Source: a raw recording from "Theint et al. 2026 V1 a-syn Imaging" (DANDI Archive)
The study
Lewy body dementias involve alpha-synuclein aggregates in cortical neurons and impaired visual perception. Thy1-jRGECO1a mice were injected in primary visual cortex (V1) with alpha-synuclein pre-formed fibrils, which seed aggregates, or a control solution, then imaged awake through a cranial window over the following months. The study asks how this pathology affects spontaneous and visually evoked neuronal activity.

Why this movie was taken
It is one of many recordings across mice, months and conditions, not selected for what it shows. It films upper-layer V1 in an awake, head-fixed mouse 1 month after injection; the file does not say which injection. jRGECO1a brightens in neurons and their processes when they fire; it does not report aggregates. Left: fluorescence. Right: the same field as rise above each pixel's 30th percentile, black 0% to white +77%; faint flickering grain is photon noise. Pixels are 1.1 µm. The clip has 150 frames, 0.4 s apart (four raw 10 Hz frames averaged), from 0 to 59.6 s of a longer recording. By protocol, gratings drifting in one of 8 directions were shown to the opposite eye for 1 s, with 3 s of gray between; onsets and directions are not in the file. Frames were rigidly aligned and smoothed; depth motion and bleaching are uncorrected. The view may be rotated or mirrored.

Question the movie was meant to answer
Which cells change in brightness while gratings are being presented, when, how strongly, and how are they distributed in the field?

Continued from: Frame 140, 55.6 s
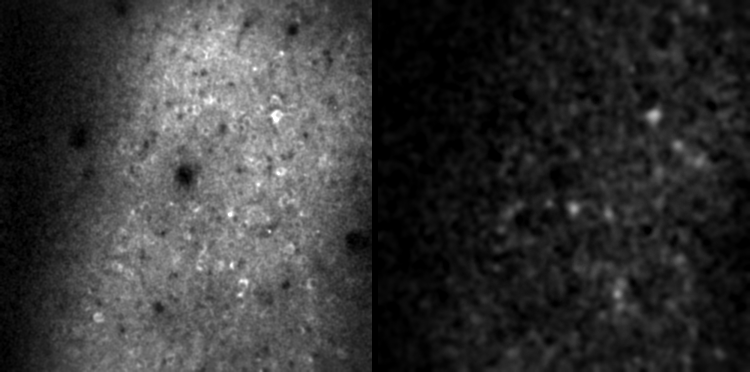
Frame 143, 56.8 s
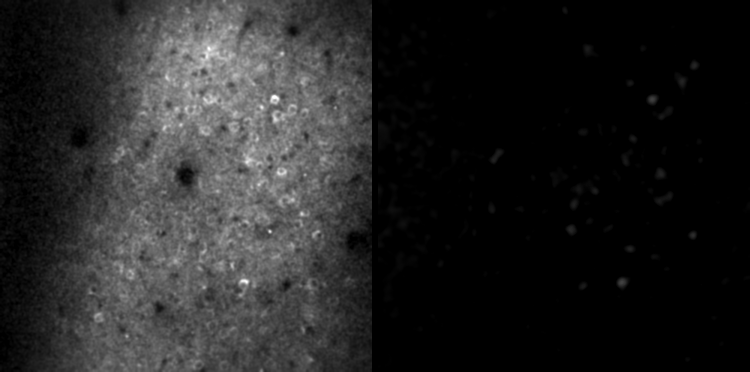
A widely spaced set of neurons becomes active together just after shared input rises, then the network subsides into near silence. At 56.0 s the neuropil is still about 6% above baseline, and four neurons brighten strongly in one step: a lower one, one beside the dim flank, one toward the well-lit edge and an upper one, the opening-frame neuron. The same four were active together at 24.0 s, 32 s or eight grating intervals earlier. If the eight directions repeat in a fixed order, this would be the same direction again, so sparse visual recruitment explains the set better than spontaneous drive.

The lower and upper neurons then dim stepwise through 56.4 s to weakly raised at 56.8 s, with their somata still visible, which fits a short tail of spikes and calcium clearance. The neuropil falls below its resting level over the same 0.8 s. Many rings remain visible, favouring a real lull.

The neuron strongest at 55.6 s has lost most of its rise by 56.0 s, as its upper neighbour brightens. Clearance in these neurons is fast enough for that, so it probably fired one brief burst.

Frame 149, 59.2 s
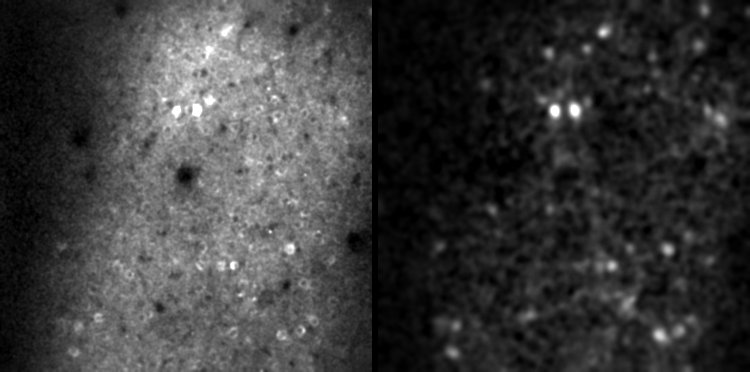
The network leaves its near silence slowly, then enters a stronger shared activation that recruits scattered neurons. At 57.2 s a neuron beside the dim flank fires almost alone. By 57.6 s the neuropil has only recovered to baseline, with patchy brightening in the upper well-lit field and one neuron above and another below the central vessel weakly raised.

From 58.8 s the neuropil rises, reaching about 10% above baseline by 59.2 s. The neuron above the vessel, not distinct at 58.4 s, returns with a close neighbour about 20 µm away. Both climb in two steps to the top of the scale, their somata filled with signal, which suggests calcium building up during repeated spikes. The same two cells peaked together at 14.8 s, so they may share input. Several lower neurons and one near the well-lit edge are also raised.

Quiet cells change no more than usual between these frames, so a depth shift explains little of the pair's rise. By the 4 s spacing of the earlier selective bursts, this activation starts late in a gray interval, just before a grating is due, so spontaneous drive is the likelier cause.

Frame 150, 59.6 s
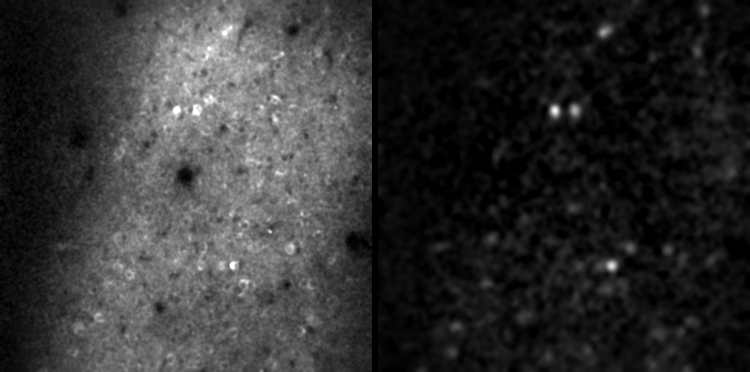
The shared activation ends within 0.4 s, leaving a handful of neurons with high calcium. The neuropil falls from about 10% to 4% above baseline across most of the well-lit field, as if common input had stopped. The pair above the central vessel stays in place but dims unequally: one neuron is still strong, while the other is moderate and its soma looks more ring-like. This suggests calcium clearance after their joint burst, with later or stronger spiking in the first. A lower neuron brightens against the general fall, so its firing probably outlasts the shared input, and an upper one stays moderately raised.

Raised cells near the lower corner lose their rise in the same step. Calcium halves in these neurons within about 110–180 ms (PMC6181368), so an end to firing is enough to explain it; quiet cells hardly change, which leaves little room for a depth shift. Another lower neuron also loses most of its rise but remains visible as a ring. By the 4 s sequence of earlier selective bursts the next grating is only just due as the clip ends, so its response, if any, is not captured.

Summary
In this patch of V1, spiking neurons admit calcium, which brightens jRGECO1a in their somata, while the neuropil reports pooled activity in labelled dendrites and axons. Two patterns overlap. Small, scattered sets of neurons fire in bursts spaced by multiples of 4 s, the grating interval: one upper neuron near 0, 4, 12, 16, 24, 32, 44, 48 and 56 s, one lower neuron from 15.6, 20.0, 23.6, 35.6, 47.6 and 55.6 s. Field-wide neuropil rises follow the gratings only loosely. They reached about 16% above baseline at 3.6–4.0 s, 8% at 6.0 s, 14% at 16.4 s, 27% at 20.0–20.4 s (the largest), 17% at 24.0 s, 15% at 29.2 s, and about 10% at 40.0 and 59.2 s, with lulls near 5.2, 13.6, 25.2, 45.2 and 53.6 s. Several rises fell in expected gray intervals, so spontaneous or arousal-linked drive probably contributed. Many ended within 0.4 s, which the fast calcium signal of these neurons allows (half-decay 110–180 ms, PMC6181368); depth shifts need not be invoked, though small ones may alter single cells.

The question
The movie answers much of this, although stimulus times are inferred. The pattern of active cells has a strong 4.0 s component, as in three other grating recordings but not in two made before a black screen. If gratings began near 3.5 s and every 4 s after, 21 of 156 active sites were brighter in the following second or so than in the gray interval, and 25 were dimmer, against about 2 each by chance. These sites are scattered through the well-lit field and its margins. Typical responses were +20–60%; the strongest exceeded the +77% display limit. The sets are selective: the set of 12 s returned at 44 s, that of 24 s at 56 s. Across the clip, grating-period patterns resembled each other most at 32 s (correlation about 0.35–0.40, other spacings up to 40 s about 0.15 or less), as expected if eight directions repeat in fixed order. Grating-linked movement could add to the 4 s rhythm but hardly to this 32 s match. Directions and tuning need the stimulus log. Without the injection identity, nothing here can be attributed to alpha-synuclein.

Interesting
1. Neuropil and somata sometimes separated. Neuropil was broadly raised at 51.6 s with one strong soma, whereas strong somata fired over quiet neuropil at 17.2, 41.6 and 47.6 s. Shared input may often stay below threshold locally, while a preferred grating drives a few cells without it. Confidence is moderate. Volumetric imaging with axonal and somatic indicators could test it.

2. Neighbouring neurons sometimes rose together: pairs at 2.8, 20.4 and 58.8–59.2 s, the last also at 14.8 s. That pair fired outside the expected grating periods, so it may share spontaneous input rather than tuning, though chance or neuropil contamination could mimic this. Correlations across the full recording, compared with distance-matched shuffles and grating tuning, would test it.

3. A compact spot below and to one side of the central vessel stayed bright in fluorescence with little rise, including at 0.0, 24.4 and 59.6 s. It might be lipofuscin or indicator in lysosomes, where jRGECO1a accumulates in these mice (PMC6181368). Its near constancy is fairly certain, its identity is not. Spectral imaging and lysosomal staining would help.

